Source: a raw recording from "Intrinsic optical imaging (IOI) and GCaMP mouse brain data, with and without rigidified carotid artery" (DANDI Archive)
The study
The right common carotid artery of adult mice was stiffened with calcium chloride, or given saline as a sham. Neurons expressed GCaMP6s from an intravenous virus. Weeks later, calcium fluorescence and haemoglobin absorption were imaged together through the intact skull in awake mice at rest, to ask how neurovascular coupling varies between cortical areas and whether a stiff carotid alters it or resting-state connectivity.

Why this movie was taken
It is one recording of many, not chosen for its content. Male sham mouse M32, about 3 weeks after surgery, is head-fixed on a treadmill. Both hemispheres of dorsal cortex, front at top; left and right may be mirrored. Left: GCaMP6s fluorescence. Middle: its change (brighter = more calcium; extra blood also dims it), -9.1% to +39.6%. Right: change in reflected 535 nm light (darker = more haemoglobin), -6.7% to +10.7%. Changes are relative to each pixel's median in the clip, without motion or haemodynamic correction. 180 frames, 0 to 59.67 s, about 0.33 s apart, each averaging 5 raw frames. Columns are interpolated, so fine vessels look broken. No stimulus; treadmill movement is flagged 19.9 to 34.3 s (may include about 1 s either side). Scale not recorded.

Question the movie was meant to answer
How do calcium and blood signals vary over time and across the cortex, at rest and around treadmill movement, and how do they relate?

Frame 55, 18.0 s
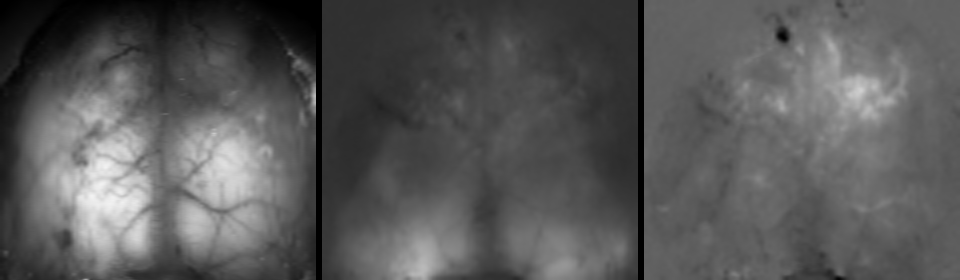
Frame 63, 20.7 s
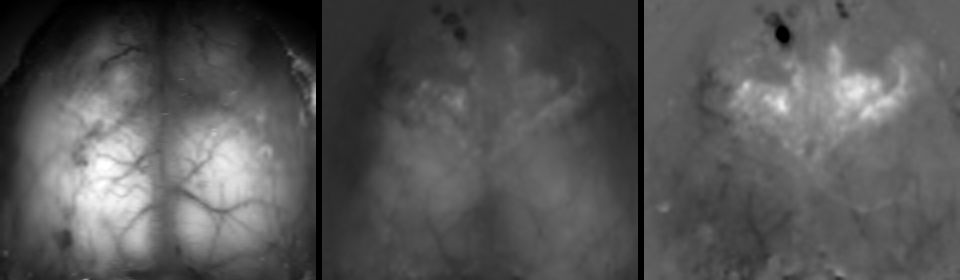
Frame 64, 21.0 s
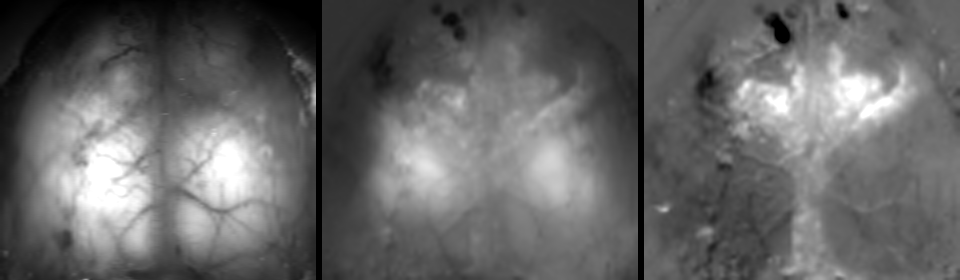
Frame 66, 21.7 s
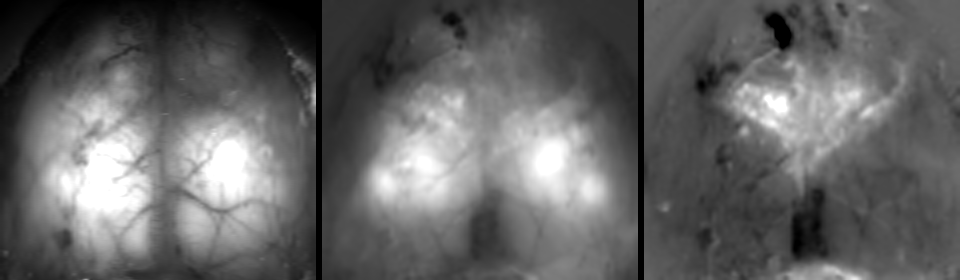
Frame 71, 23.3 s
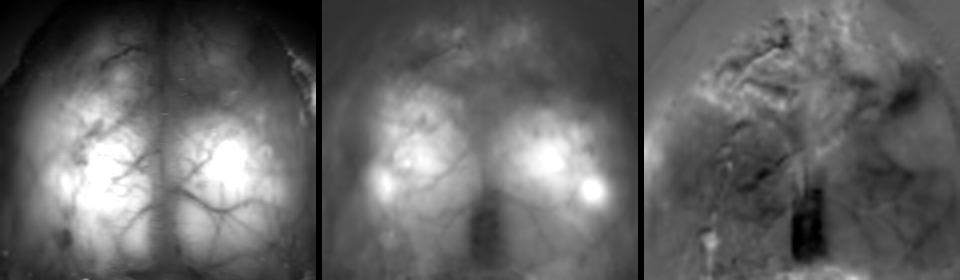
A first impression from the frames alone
Frontal haemoglobin signal falls seconds before the posterior calcium burst and flagged movement. Seen: frontal reflectance brightens from about 16.0 s, is bilateral by 17.0 s and strengthens to 21.0 s. This starts before the posterior calcium burst (18.0 s) and about 4 s before the movement flag, while the raw vessel pattern is still in place. Local calcium shows only weak brightening with the same fine texture, as unmasking by blood loss would give. Known: arousal and sympathetic or noradrenergic tone can constrict vessels without local spiking. Inference: an arousal-linked vascular change may lead neural activity and movement here, the reverse of local neurovascular coupling. Depth or pressure change between brain and skull remains an alternative.

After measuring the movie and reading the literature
Frontal blood signal drops before running, not activity
About four seconds before a mouse's recorded treadmill movement, the front of the skull window brightened as if it held less blood, but in this single event calcium activity in some posterior and lateral cortex rose at the same time or slightly earlier, so the blood signal did not clearly come first.

A sham mouse shows one clear change over the front of its cortex before it is recorded as moving. In green reflectance both frontal regions and the midline brighten by 2.55% on average between about 15.3 and 16.7 s, above all 105 still-period windows tested (maximum 1.86%), though the first second of the clip, left out of that null, holds a larger rise. It is a step, a plateau, then a larger jump when the animal runs. It precedes the large 18.0 s calcium burst and the movement flag.

Its claimed lead over posterior activity is not supported. On a fixed grid, 29 of 60 posterior and lateral blocks rise by at least 3% at this time; 25 of 29 reach half-rise before the frontal region and none more than a frame later. This holds for 1 event, and part of the early timing is recovery from a dip. The calcium event is also partial: the left posterior area hardly responds, and 8% of still windows show a mean rise as large.

The cause is untested: there is no body, face, pupil or pressure record. An unflagged movement or arousal event driving both signals is my best guess (0.45), since 3 of 3 frontal rises have calcium events near them. Against it, 4 of 6 other calcium events have little or no frontal rise, and order varies between the three frontal events. Chance coincidence is therefore a serious rival.

Nor is blood loss proven. In-plane shift at the step is at most 0.04 px, with a detectable posterior shift, but the displacement regressors explain only 7.9% even in real motion frames. Both colours change almost equally, as veins also do, which does not separate blood from displacement. The V-shaped rear edge may be the frontal bone or the motor border; this is inference.

Processing: averaging five raw frames limits ordering to about 0.33 s, so a lead or lag of one frame is not meaningful. Column interpolation and smoothing blur vessels and make texture comparisons weaker. The per-pixel median cannot make a step between frames. Dim-pixel damping may scale frontal amplitudes. The excerpt cuts off the 0-2 s event and holds only one bout of a longer recording, so repeatability is not tested.

The other movie, a different mouse and treatment, shows no lead in 0 of 2 bouts. The nearest opened paper, Zhang and colleagues, reports increased frontal reflectance with locomotion in 11 mice; Eyre and colleagues report early venous haemoglobin loss. What remains new is the early timing in one event. The source passages read do not report it.

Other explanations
(1) Axial or tilt displacement of brain against skull without real blood loss (about 0.25). For: the same region changes abruptly in running; both channels change nearly equally; small posterior shift (4.3 sd). Against: in-plane step at most 0.04 px; shift/blur explain under 5%, but the positive control is weak (7.9%).
(2) Slow spontaneous frontal blood-volume change, with calcium coinciding by chance (about 0.18). For: 4 of 6 other calcium events lack a frontal rise, the calcium event is ordinary in size, and similar frontal rises occur at 0-2 and 7-9 s. Against: the step exceeds all 105 still windows; 3 of 3 frontal rises have calcium nearby.
(3) First reader's arousal-driven constriction leading neural activity (about 0.10). For: precedes the 18.0 s burst and the flag; the 0-2 s rise comes mostly before its calcium peak; left posterior has almost no calcium rise. Against: 25 of 29 rising blocks reach half-rise before the front; 0 of 2 bouts in the other mouse show a lead.
(4) Illumination, scaling or splice (about 0.02). Against: regional, opposite sign posteriorly, and seen as a difference between frames.

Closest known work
Nearest: PMC6893036 (Zhang et al. 2019; opened, passages): locomotion significantly increases 530 nm reflectance in frontal cortex (n=11 mice) while FL/HL reflectance falls; modelled as frontal vasoconstriction. Same sign, region and similar wavelength. Left as new: only a step about 4 s before the flag, with simultaneous calcium, in 1 event.
PMC11931294 (Eyre et al. 2025; opened, passages): early HbT decrease in draining and meningeal veins at locomotion onset (2343 events, 40 mice); cites Gao & Drew for intracranial pressure rising just before locomotion. Differs in location and timing.
PMC4181491 (Gao & Drew 2014 abstract; opened): most dural vessels constrict during locomotion while pial vessels dilate. Different area; onset timing not given.
PMC8802326 (not opened, search abstract only): fidgeting drives spontaneous neural and haemodynamic fluctuations.
PMC11792086 (source; opened): no corresponding result in passages read.

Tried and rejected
First-report blocks were chosen for their rise at the step (circular); replaced by a fixed 60-block grid and four baselines. That weakened the common-cause reading: 4 of 6 other calcium events lack a frontal rise. Lateral shift as cause: little at the step, but weak positive control (R2 0.079). Channel ratio: did not discriminate. Lagged correlation of frontal change with posterior calcium in still periods: -0.02 to 0.38, no clear coupling (6-46 frames), and -0.29 to 0.07 after movement; the 46-56 window is too short to use. Still-pair texture null sd 0.31, so correlations of 0.35-0.41 are not strong; the 0.78 match to 18.7 s shares its baseline frames, so is inflated.

